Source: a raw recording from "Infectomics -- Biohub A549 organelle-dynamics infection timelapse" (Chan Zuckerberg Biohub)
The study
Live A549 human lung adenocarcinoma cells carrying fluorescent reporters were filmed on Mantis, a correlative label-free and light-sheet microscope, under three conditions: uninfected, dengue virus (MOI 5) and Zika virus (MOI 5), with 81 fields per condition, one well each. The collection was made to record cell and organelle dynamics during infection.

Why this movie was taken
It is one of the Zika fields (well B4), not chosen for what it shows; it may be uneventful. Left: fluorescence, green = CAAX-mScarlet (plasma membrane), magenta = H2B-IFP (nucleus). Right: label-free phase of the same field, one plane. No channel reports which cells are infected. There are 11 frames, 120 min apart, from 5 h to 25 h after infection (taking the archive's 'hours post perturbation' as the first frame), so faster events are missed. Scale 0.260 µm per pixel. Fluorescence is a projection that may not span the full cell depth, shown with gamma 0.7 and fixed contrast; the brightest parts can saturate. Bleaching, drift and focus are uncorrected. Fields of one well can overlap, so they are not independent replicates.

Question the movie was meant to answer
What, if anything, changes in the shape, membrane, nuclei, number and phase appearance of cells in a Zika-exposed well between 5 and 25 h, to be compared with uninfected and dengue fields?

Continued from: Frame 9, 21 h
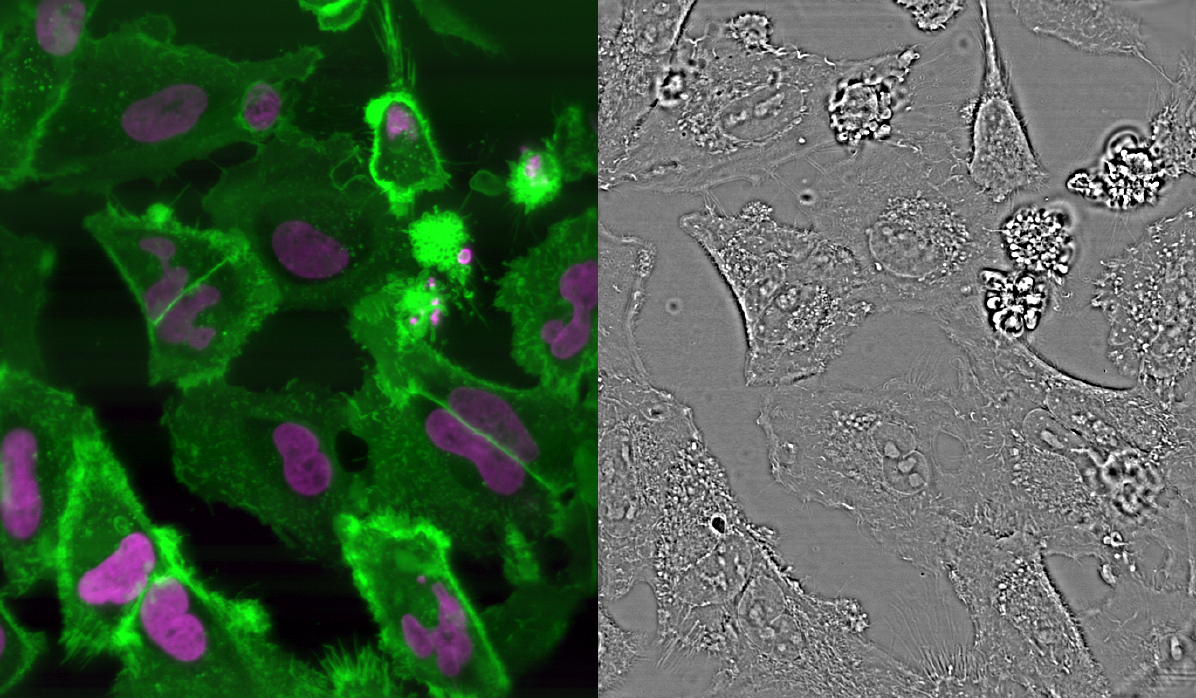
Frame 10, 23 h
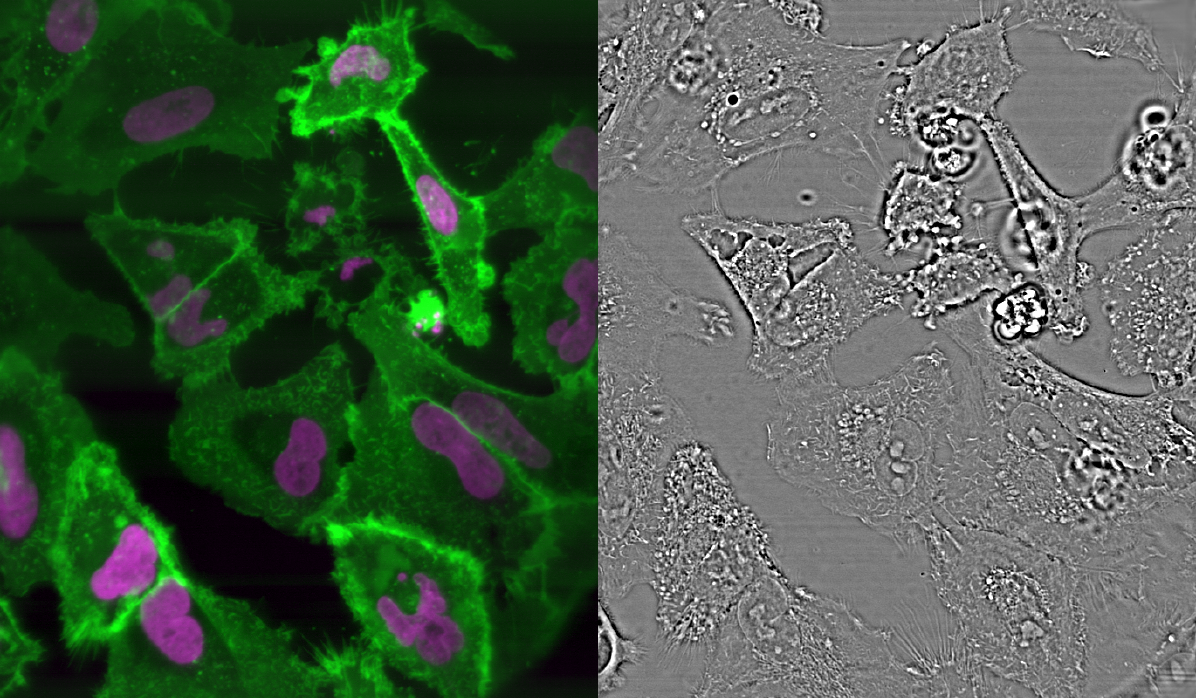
The large central cell, flat with an intact nucleus at 21 h, has divided or is very likely to have done so. Two compact cells now flank its former position, each with one dense, bar-shaped H2B mass of about 23 µm² and the same weak CAAX signal. The masses are similar in size and nearly twice as dense as the earlier nucleus, as expected of daughters respreading in late telophase before their chromatin decondenses. The metaphase and anaphase fell between frames, so contraction with nuclear condensation is not strictly excluded.

The dying group is being dispersed. One corpse persists, smaller and with beaded H2B. The other two have lost their bright CAAX and H2B masses from where they lay, although refractile bodies remain nearby in phase, so they may have lifted out of the projection or broken down. The possible fourth dying cell has also left its site, and refractile bodies with an H2B speck now lie beside the upper daughter. The teardrop-shaped cell has stretched into the vacated space, trailing a membrane strand to a broad cell entering from above.

A new change appears in the earlier likely daughter pair: several large, sharp-walled clear spaces open in phase, one about 12 µm long beside the membrane line between the two cells and others inside the upper one. They could be swollen vacuoles or, along the border, a cleft between cells. Zika can drive vacuoles from the endoplasmic reticulum [PMC6971992], but nothing here shows their origin.

At lower right, the multilobed nucleus keeps its horseshoe shape around a granular cluster. Zika replication vesicles can gather on one side of the nucleus in A549 cells [PMC13288479], but this nucleus's earlier lobing makes that only a guess. No new apoptosis is clear.

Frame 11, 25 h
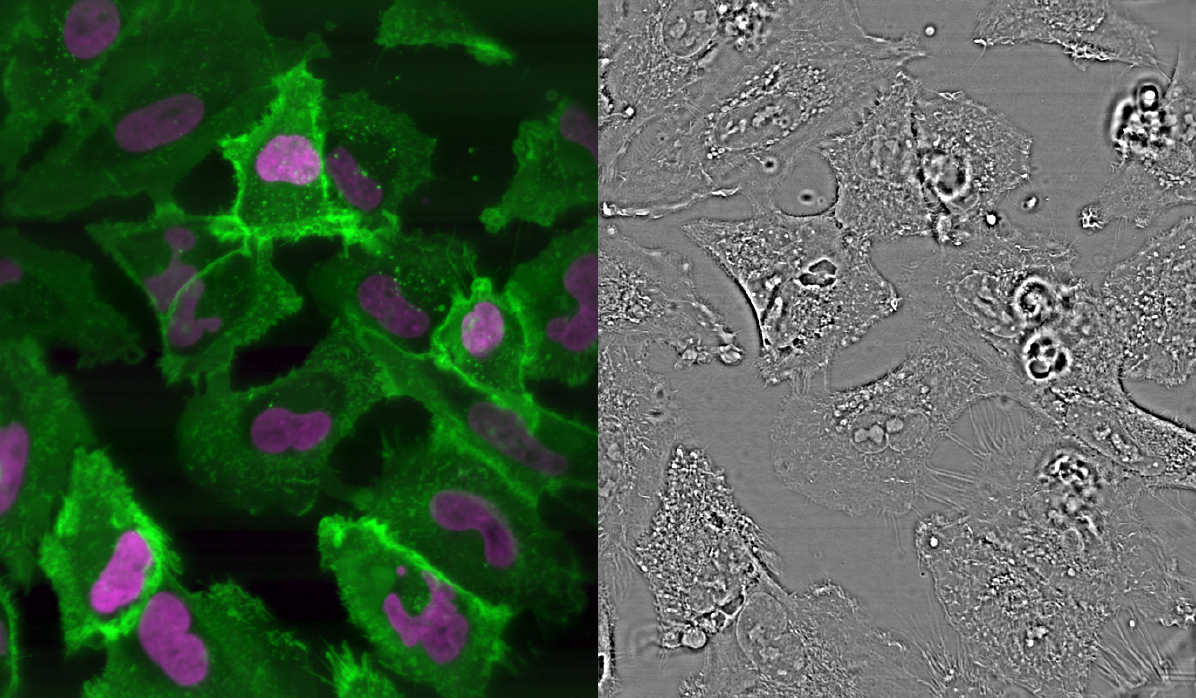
The division inferred at 23 h is now well supported, because the two compact cells have respread into separate, weakly CAAX-labelled neighbours with smooth nuclei of about 130 and 175 µm². This makes nuclear breakup unlikely: their chromatin has decondensed and interphase nuclei have reformed. CAAX puncta cluster beside both nuclei, probably in endosomal or Golgi-derived membranes. The earlier likely daughter pair, by contrast, still has irregular H2B pieces joined by a thin neck, consistent with faulty segregation. Its clear spaces have changed within 2 h: the long one and those in the upper cell have gone or shrunk, and a bilobed one about 10 µm across lies by the shared border. The pair remains attached, so this vacuole-like change has not become death. At lower left, a CAAX-bright cell is densely granular, with smaller clear spaces along its border.

The teardrop-derived cell has lost its strand to the broad cell and shortened beside the lower daughter; the broad cell has spread against the upper one. Below, a gap crossed by probable retraction fibres has opened as neighbours moved apart.

The last corpse's bright CAAX and H2B are gone, but refractile bodies persist nearby, so it may have broken down or left the projection; engulfment is unproven. The lower-right nucleus still curves around its granular cluster. No new death is clear. Cells still migrate and probably divided shortly before 25 h, and attributing the earlier deaths to Zika needs the uninfected fields.

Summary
A549 cells form a loose epithelium in which actin-driven protrusion, adhesion and actomyosin tension continually remake contacts. From 5 to 15 h the cells mostly migrated: gaps opened, bridges tightened and parted, and ruffled edges spread over free substrate. Retracted cells generally appeared to respread. DNA-bearing debris at 5 and 15 h shows that some death preceded the collapse seen later.

One long-tailed cell rounded at 17 h, leaving probable retraction fibres, and by 19 h had probably become a daughter pair with irregular H2B. By 21 h three neighbouring bodies were blebbing, with broken or clumped chromatin, most consistent with apoptosis of three cells; a fourth was probably dying. By 23 h the flat central cell had very probably divided into two cells with dense H2B bars, which had smooth interphase nuclei by 25 h. The corpses lost bright CAAX and H2B, though refractile bodies stayed nearby. At 23 h large clear, vacuole-like spaces opened in the earlier daughter pair, and they had changed shape by 25 h.

The observed collapse was therefore local and late, while surrounding cells kept their attachments, moved and probably divided. Because frames are 2 h apart, neither metaphase or anaphase nor the onset of death was captured.

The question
The movie answers this partly. It shows changes in shape and contacts throughout (5, 11 and 15 h), clustered death with condensed H2B (21 h), probable divisions (17–19 and 21–23 h) and late clear spaces in phase (23–25 h). Cells cover more of the field by the end, but migration across its borders prevents a reliable count of growth or loss. CAAX and H2B brightness cannot be compared safely because bleaching and sampling depth are uncontrolled.

Comparison is suggestive, not conclusive. Blebbing or refractile dead bodies also appear late in one other Zika and one dengue field, each with a spread cell ringed by clear vacuoles at 25 h. In three sampled uninfected fields no comparable death cluster or vacuole-ringed cell was seen, but debris, granular contracted cells and misshapen or indented nuclei occur there too. The uninfected fields are also more crowded, and each condition is one well. In other work an epidemic Zika strain gave no detectable apoptosis in A549 cells at 24 h, and an African-lineage virus affected about 10% of infected cells by then [PMC6912272]. With no infection marker, no change here can be assigned to Zika.

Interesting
1. The paired-nucleus cell had a small nuclear bud by 9 h, compacted by 19 h and was probably among the dead by 21 h. Earlier chromosome damage may have predisposed it to die. Confidence is low, from one cell. Tracking budded and smooth nuclei with a caspase reporter in infected and uninfected wells would test this.

2. Refractile bodies persist at 25 h where spread neighbours now cover the death site. Neighbours may engulf corpses: in an uninfected field one cell holds an H2B-bearing body inside a CAAX-lined pocket, apparently engulfed, for hours. Bodies resting on top are equally plausible here. Confidence is low; z-stacks with a pH-sensitive corpse label would separate these.

3. Clear spaces appear within 2 h in the daughter pair, and vacuole-ringed cells occur in the other Zika and dengue fields. Zika can cause vacuoles derived from the endoplasmic reticulum and paraptosis-like death [PMC6971992], but clefts between cells could explain those at the border, and these cells were still attached at 25 h. I am fairly sure of the spaces, not their cause. An endoplasmic reticulum reporter with viral antigen staining would test it. The lower-right horseshoe nucleus (21–25 h) is weaker evidence, because it was lobed earlier and an uninfected cell also has an indented nucleus.

